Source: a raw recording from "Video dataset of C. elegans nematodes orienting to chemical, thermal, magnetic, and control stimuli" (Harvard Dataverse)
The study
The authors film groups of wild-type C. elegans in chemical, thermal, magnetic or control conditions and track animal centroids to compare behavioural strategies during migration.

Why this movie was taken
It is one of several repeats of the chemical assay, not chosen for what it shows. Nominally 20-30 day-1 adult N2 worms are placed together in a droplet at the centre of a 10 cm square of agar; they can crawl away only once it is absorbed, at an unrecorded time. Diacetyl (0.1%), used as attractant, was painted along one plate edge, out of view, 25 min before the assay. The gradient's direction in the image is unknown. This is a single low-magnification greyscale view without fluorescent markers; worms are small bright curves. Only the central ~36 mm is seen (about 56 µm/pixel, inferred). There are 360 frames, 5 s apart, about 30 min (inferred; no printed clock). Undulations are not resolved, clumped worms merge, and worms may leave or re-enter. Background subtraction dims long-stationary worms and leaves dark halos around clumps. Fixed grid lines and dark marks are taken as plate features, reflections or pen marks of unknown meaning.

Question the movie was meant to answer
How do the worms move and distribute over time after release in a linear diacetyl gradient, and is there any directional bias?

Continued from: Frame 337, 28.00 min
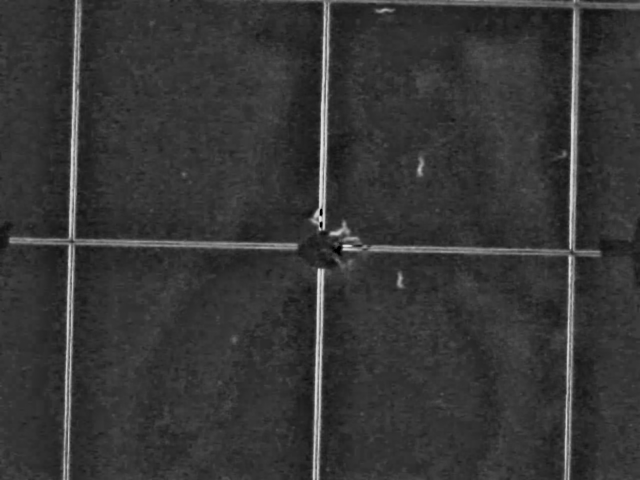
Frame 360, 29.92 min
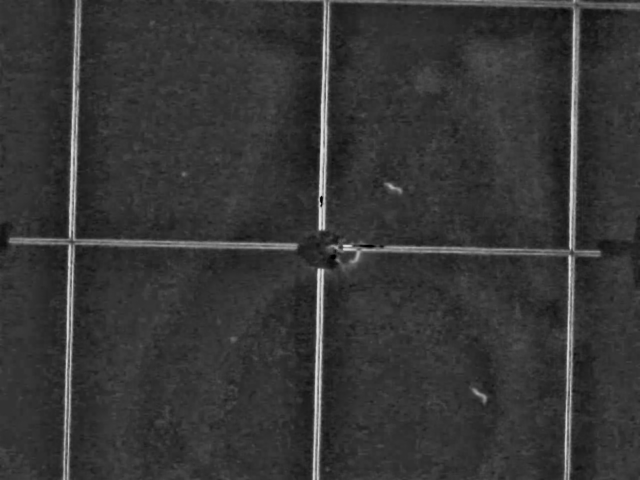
The worms that had regathered are leaving again, so the renewed occupancy I described at 28.0 min was mostly temporary. Three worms moved about 2-3 mm off the rim by 28.7 min, while others crossed the vacated patch; fewer bodies remain at the rim now.

Two worms ran in succession through roughly the same sector of the favoured half, nearly straight at about 0.22 and 0.17 mm/s. A third, beyond the far vertical line, ran at about 0.2 mm/s on a nearly opposite course, toward the fourth side, and then idled near the field's edge; a fourth followed into the same corner, turned outward and ran on until it faded. Sustained runs without visible reversals fit AWA-driven reversal suppression, but roaming worms make them too.

Nearer in, two worms probably met on the vertical line; one apparently left at about 0.2 mm/s while the other lingered.

At the end of the movie the visible worms still occupy one half, which is compatible with diacetyl bias. However, diverging headings, returns, uncounted departures and the unknown gradient direction leave attraction unproven.

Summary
Adult *C. elegans* crawl by passing dorsoventral bends along the body. From other work, AWA neurons detect diacetyl through ODR-10, with AWC also responding, and worms climb its gradient by suppressing turns and steering (PMC6054637). Here, release dominated first. From 0 to about 4 min the worms stayed in one clump, its changing outline showing that they were active but confined, probably by capillary forces in residual liquid. Two or three broke out at 4.2-4.8 min and two more at 6.0 and 6.8 min, running at about 0.2 mm/s; release then stalled for about 3 min. By 17.1 min the clump had loosened into separable bodies, with worms escaping in several directions. Around 20-24 min escapees mostly occupied one broad side, some making nearly straight runs, others curving or turning back. Break-up on several sides at 24.2-25.8 min left about nine worms visibly free. They then combined runs with pauses, sharp turns and brief contacts. Several regathered at the release point by 28.0 min and mostly left again by 29.9 min, when few worms remained in view.

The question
The movie answers this partly. It shows delayed, staggered release (0.00 and 17.09 min), followed by exploration at roughly 0.1-0.3 mm/s. The bias is strong: nearly nine-tenths of tracked positions beyond 3 mm lay in one half of the field, and all 15 departures that could be followed to the edge were on that half, though their directions fanned over about 150 degrees. Worms that strayed onto the opposite side (17.1, 25-26 min) went no farther than about 7.5 mm and turned back, some passing the release point or crossing onto the favoured half, which exit position alone does not explain well. Movement there also leaned toward the favoured side overall, whereas in two unscented control plates from the same collection it averaged close to zero. But both control plates were lopsided too, with about 70 and 80% of positions in one half and, in one, 19 of 20 departures, while two other diacetyl plates showed little or only weak net drift. Lone worms also make long directed runs without any stimulus (PMC3818405). A directional drift is therefore likely on this plate, but attraction to diacetyl is not demonstrated: the gradient's direction is unknown, identities can swap, and one plate is one sample. The plate's orientation, and more plates of both kinds, would be needed.

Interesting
First, release was intermittent, and freed worms soon reached normal speed. This could mean that capillary confinement sets when each animal begins its search. I am fairly confident of confinement, less of its cause; varying droplet volume or blotting it would test this.

Second, worms returned to the release point repeatedly, singly from 12.4 min and as a group around 26.9-28.0 min, and mostly left again. Moisture, carried-over bacteria, worm odours or ordinary local search could explain it. Worms also linger around the release point on unscented control plates, so diacetyl is not needed for this; attraction to the site is speculative. Washing worms thoroughly, and comparing returns to worm-conditioned, buffer-only and dry spots, would separate these.

Third, worms that met sometimes moved together briefly (25.75 min), then split (26.34 min). Contact might transiently alter heading through mechanosensation, but chance or a shared odour could align them. Confidence is low. Higher-resolution tracking could compare turning after contacts with matched non-contact controls, including *mec-4* mutants, which lack normal gentle-touch responses, and *odr-10* mutants.

